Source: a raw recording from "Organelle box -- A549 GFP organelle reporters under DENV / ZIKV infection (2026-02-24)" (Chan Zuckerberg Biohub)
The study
Live A549 human lung adenocarcinoma cells, each well carrying one GFP-tagged organelle marker, were imaged in 3D every 6 h on a spinning-disk confocal in two uninfected wells, one dengue well and one Zika well.

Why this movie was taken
It is one of 9 fields from the Zika well (D1) for the MAP4 marker; the collection allows comparison with uninfected (A1, B1) and dengue (C1) wells. It was not chosen for what it shows and may be uneventful. Left panel: GFP-tagged MAP4, a microtubule marker, as a maximum projection that may not span the cells' whole depth (gamma 0.7; brightest parts can saturate). Right panel: label-free phase, one plane, same field. 0.352 µm per pixel. Four frames, at 0, 6, 12 and 18 h after the first; filming began a few hours after virus was added, dose not given. No channel reports which cells are infected. Cells can move, divide or detach unseen between frames. No bleaching, drift or focus correction was added. Fields of one well may overlap and are not independent replicates.

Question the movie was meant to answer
Do the MAP4 signal and the appearance or number of cells change over 18 h in a Zika-exposed well, and if so, how?

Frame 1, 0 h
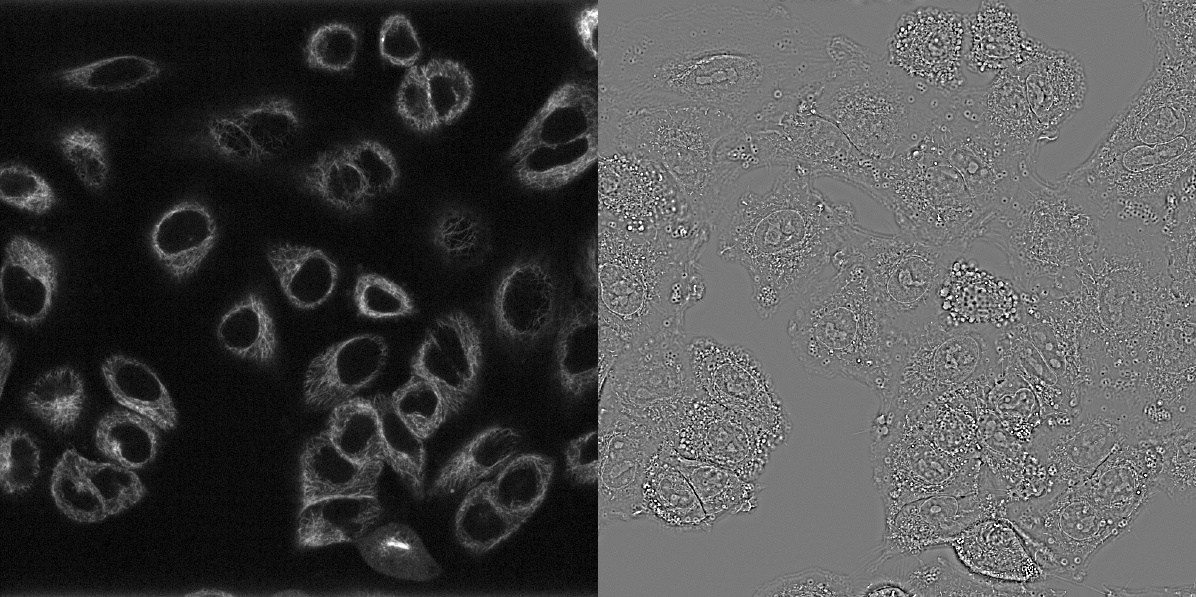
The A549 cells, a human lung adenocarcinoma line, are filmed here through their microtubules, the tracks that position the ER and Golgi, carry cargo and build the mitotic spindle. MAP4 binds along the microtubule lattice and stabilises it, so the GFP signal reports MAP4-decorated microtubules. Zika replicates on ER membranes. In other work on A549 cells and neural progenitors, its replication vesicles gather at the microtubule-organizing centre on one side of the nucleus, and a microtubule cage encloses both vesicles and nucleus (PMC13288479). The movie asks whether the array, or cell survival and division, changes in this well.

At this early stage most cells have intact interphase arrays. Fine filaments wrap dark, MAP4-free nuclei and are often denser on one side, probably where the centrosome and Golgi lie. The cells spread well beyond this signal in phase, so the projection probably misses much of the thin periphery; these perinuclear rings therefore cannot be read as viral cages. One cell near the bottom has diffuse MAP4 and a short, intense bar about 11 µm long, most likely a mitotic spindle, suggesting the population is still cycling.

The cells form an incomplete sheet with open gaps. Several are heavily granular, one near the centre packed with vesicles or droplets, yet a compact MAP4 ring persists at its position. Granularity alone does not identify infection, and no infected cell can be named.

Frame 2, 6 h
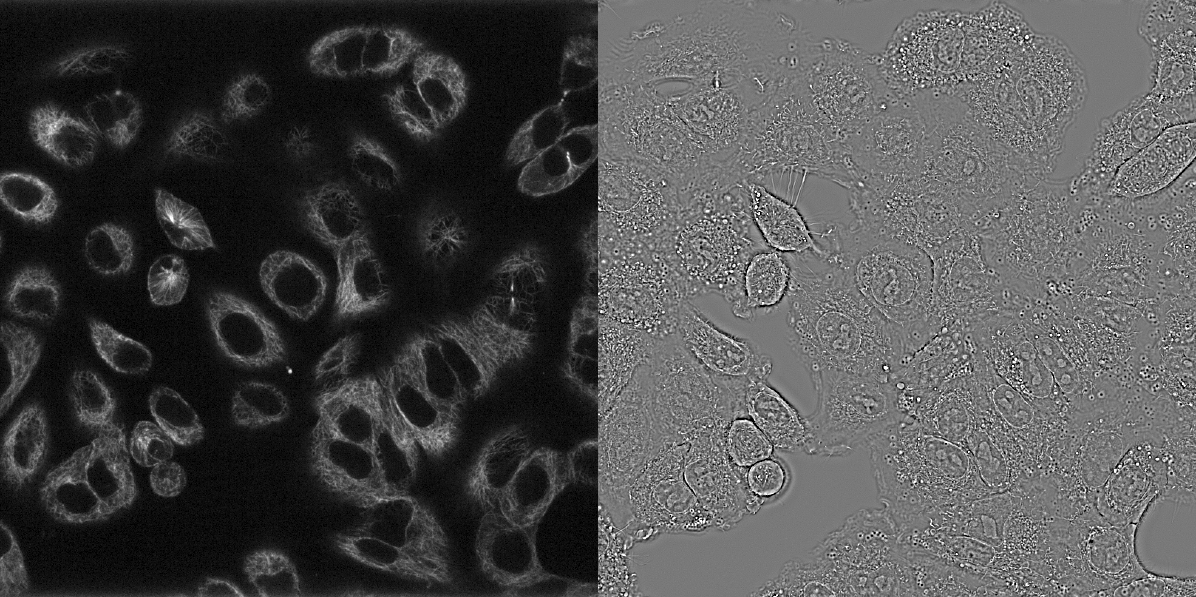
Cells in this well are still dividing and rebuilding interphase arrays, so at 6 h there is no sign of general microtubule collapse. Beside the central gap, two compact neighbours have MAP4-decorated microtubules fanning from a bright focus in each. They are probably sister cells just out of mitosis, regrowing their arrays from the centrosome before they respread; thin fibres still tether one to the cells above it. At right, two bright MAP4 rods about 11 µm long together lie end to end with a dark gap between them, joining two arrays. This is how the microtubule bridge of late cytokinesis looks, with the unlabelled gap at the midbody. A raised cell body at the right edge has a similar bright bar between two dark nuclei and may also be finishing division. Two small round cells touching at lower left may be another new pair. The earlier spindle is gone and two interphase nuclei now lie near its site, which fits completed division, though the cell cannot be traced across 6 h.

By eye the field holds about 55 cells against about 43 at 0 h, and cell-free area has fallen from about 15% to 9%. Many cells look less granular, and the vesicle-packed central cell is no longer recognisable; it may have recovered, moved or detached. The rings around nuclei persist much as before, giving no evidence for new viral cages.

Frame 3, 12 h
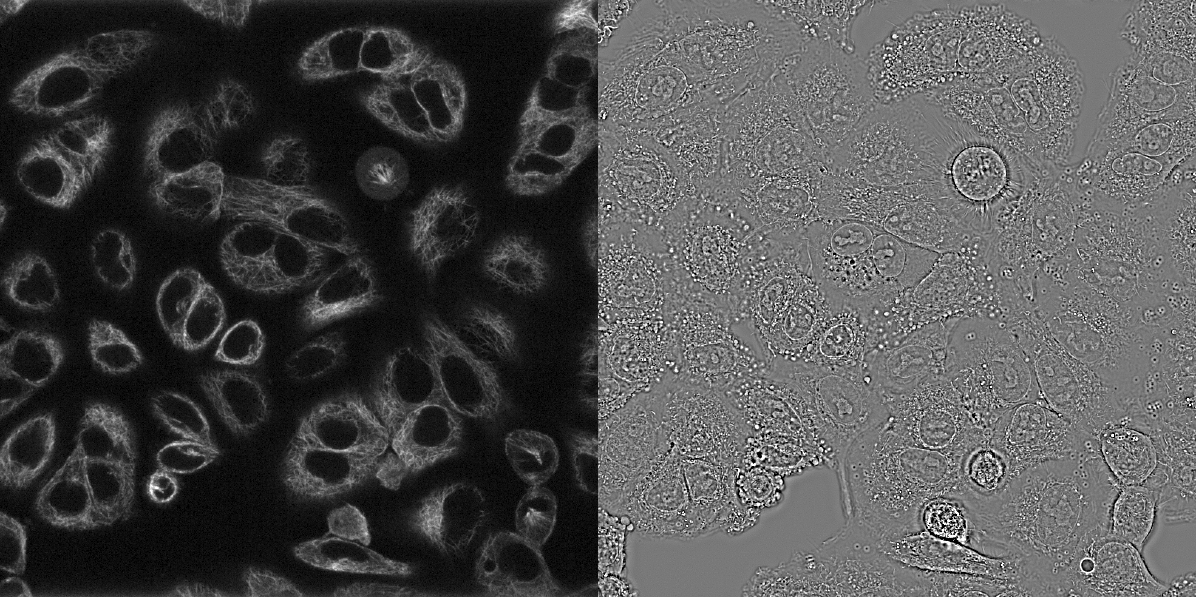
The population is still cycling and closing its sheet, but a few cells now look stressed. Near the top centre, a cell has rounded up for mitosis to about 20 µm across: MAP4 concentrates on a compact spindle over a diffuse cytoplasmic pool, and retraction fibres anchor the cell to the substrate. At lower right, two touching compact cells, each with a bright MAP4 focus, are probably new sisters. The central gap has filled, cell-free area has fallen to about 5%, and the two cells with fanned arrays are no longer recognisable there, consistent with respreading. A nearby cell seems to hold two nuclei in one array, with dark vacuoles or droplets beside them. Each nucleus covers roughly half the area of the single large nucleus near that site at 6 h, which fits nuclear division with failed cytokinesis, though fusion is possible.

Two round, granular bodies 13–14 µm across at lower centre match patches of diffuse MAP4 with few clear filaments; they may be dying cells, or cells just out of mitosis that have not yet rebuilt their arrays. By the lower gap, where the small round pair lay, a vesicle-rimmed cell has its MAP4 drawn into a bright ring only about 10 µm wide. It is the clearest sign of a failing cell, perhaps one of that pair. Several left-centre cells have MAP4 squeezed into thin rims. Zika damage could do this, but so could crowding or ordinary death. Most arrays remain filamentous.

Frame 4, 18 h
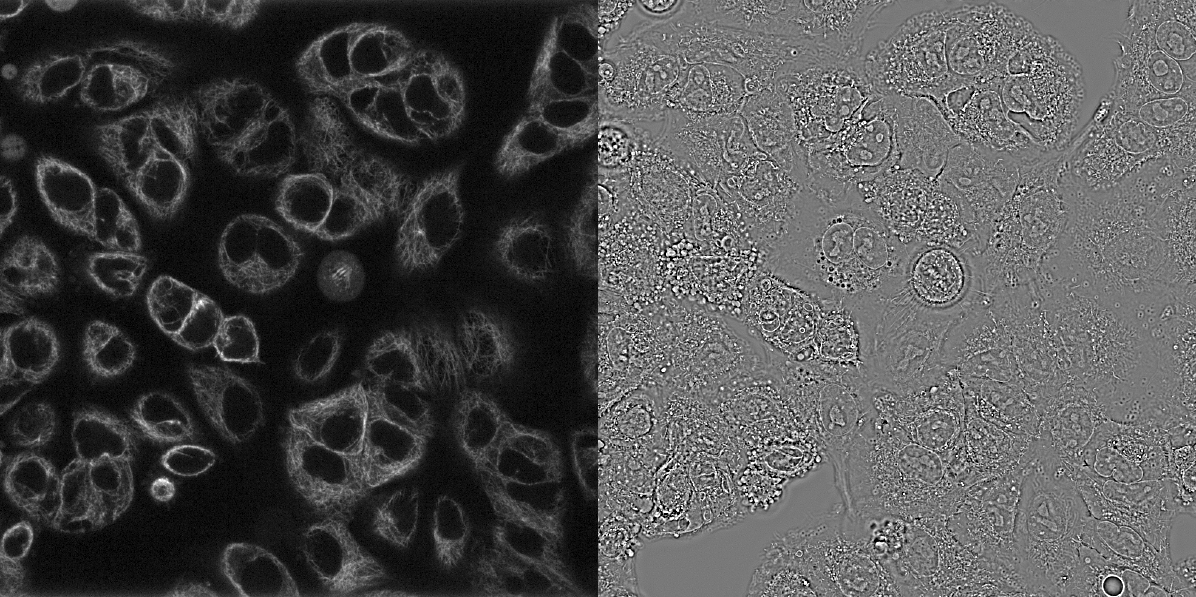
The population is still dividing and most arrays remain filamentous, but vesicle-packed cells are now much more widespread. Near the centre, a rounded cell holds a MAP4-decorated spindle. It is probably a new division, because the 12 h mitotic cell would have had to move about 39 µm, although a stalled mitosis that drifted cannot be excluded. Other rounded cells with diffuse MAP4 at the left and top edges may be mitotic or dying. At lower right, spread interphase cells occupy the site of the compact pair, as expected if sisters respread. The cell with two nuclei keeps both beside one shared MAP4 wedge, strengthening the binucleate reading.

The small cell by the lower gap has lost most of its central space and is now a bright MAP4 ball about 9 µm wide inside a granular clump, so it is probably dying. A second clump, without MAP4, near the earlier round bodies is probably death debris. The left-centre cells with thin MAP4 rims now touch as an angular group with sharp edges and round vacuoles. Their combined MAP4 area and rim brightness are nearly unchanged from 12 h, so the outer cytoplasm has retracted without further compaction of the array. Clear spaces, either vacuoles or gaps between retracting cells, have opened in the granular colony at the top. Several cells have dense filaments beside indented nuclei. Zika cages could look like this, but so could ordinary centrosomal arrays.

Coarsely granular cytoplasm covers about 26% of the sheet, up from 15% at 12 h; uninfected fields at this time have 12–16%. A Zika effect is therefore plausible, but one well and no infection marker cannot prove it.

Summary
A549 microtubules organise the cytoplasm in interphase and are rebuilt into a spindle at division; MAP4-GFP reports both states. At 0 h most cells had filamentous arrays around MAP4-free nuclei, and one contained a probable spindle. By 6 h two compact neighbours had arrays fanning from bright foci, probably sisters regrowing microtubules before respreading. Two MAP4 rods meeting at a dark gap marked a late cytokinetic bridge, and the sheet was advancing into open space. At 12 h a rounded cell with retraction fibres held a spindle, another compact pair lay at lower right, and the central gap had closed. At 18 h a rounded cell near the centre again held a spindle, while spread interphase cells occupied the pair's site. Division and spreading therefore probably filled the gaps together, although migration into the field cannot be excluded. Stress was local at 12 h: one small cell had its MAP4 drawn into a bright ring, and by 18 h it was a compact ball, probably dying. By then vesicle-packed cells had become widespread and a debris clump had appeared. Most arrays stayed filamentous throughout.

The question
The movie answers this partly. MAP4 changed in individual cells, through spindle assembly (0, 12 and 18 h), post-mitotic regrowth or cytokinesis (6 and 12 h) and collapse of one small cell (12 to 18 h). I saw no general loss of filaments, and the level of the brightest MAP4 stayed level. Cells counted by eye, including those cut by the edge, rose from about 43 to 55, 59 and nearly 70, and cell-free area fell from about 15% to 9, 5 and 4%. Three uninfected fields also filled in, from 26–32% free to 2–7%, so spreading here is not a Zika effect. Coarse granularity eased from 13% to 8% of the covered area by 6 h, then rose to 15% and 26%. Two other fields of this Zika well reached 27–29% at 18 h, against 12–16% in uninfected fields. That hints at an effect of infection, but all the Zika fields come from one well and infected cells are unmarked. In another A549 study, cell rounding began to lower impedance about 24 h after infection (PMC9431523), so this movie may end as damage begins. Six-hour gaps also hide deaths and divisions.

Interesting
1. A cell holds two touching nuclei in one MAP4 array at 12 and 18 h. A cell with one large nucleus, about twice the area of either, lay near that site at 6 h, so cytokinesis may have failed between frames; fusion is possible. I am fairly confident it is binucleate, not of its origin. Imaging every 5–10 minutes with nuclear and membrane markers, in infected and uninfected wells, would test this.

2. The rounded spindle-bearing cells at 12 and 18 h are about 39 µm apart, so they are probably separate mitoses, though one stalled cell could have moved. Zika disturbs mitosis in neural progenitors (PMC5180086), but a delay here is only a guess; uninfected fields also show rounded spindle-bearing cells. Mitotic duration, with a chromosome marker and viral antigen staining afterwards, would decide.

3. MAP4-free nuclear spaces look more indented at 18 h in the three Zika fields: by a crude outline measure about 39% were indented, against about 19% in three uninfected fields. Replication vesicles cluster beside the nucleus inside a microtubule cage in Zika-infected A549 cells (PMC13288479), which could indent it; crowding, vacuoles or overlapping cells could do the same. The outline measure is rough and the fields are not independent. Full-depth volumes with tubulin, nuclear and viral envelope staining, in replicate wells, would separate these.

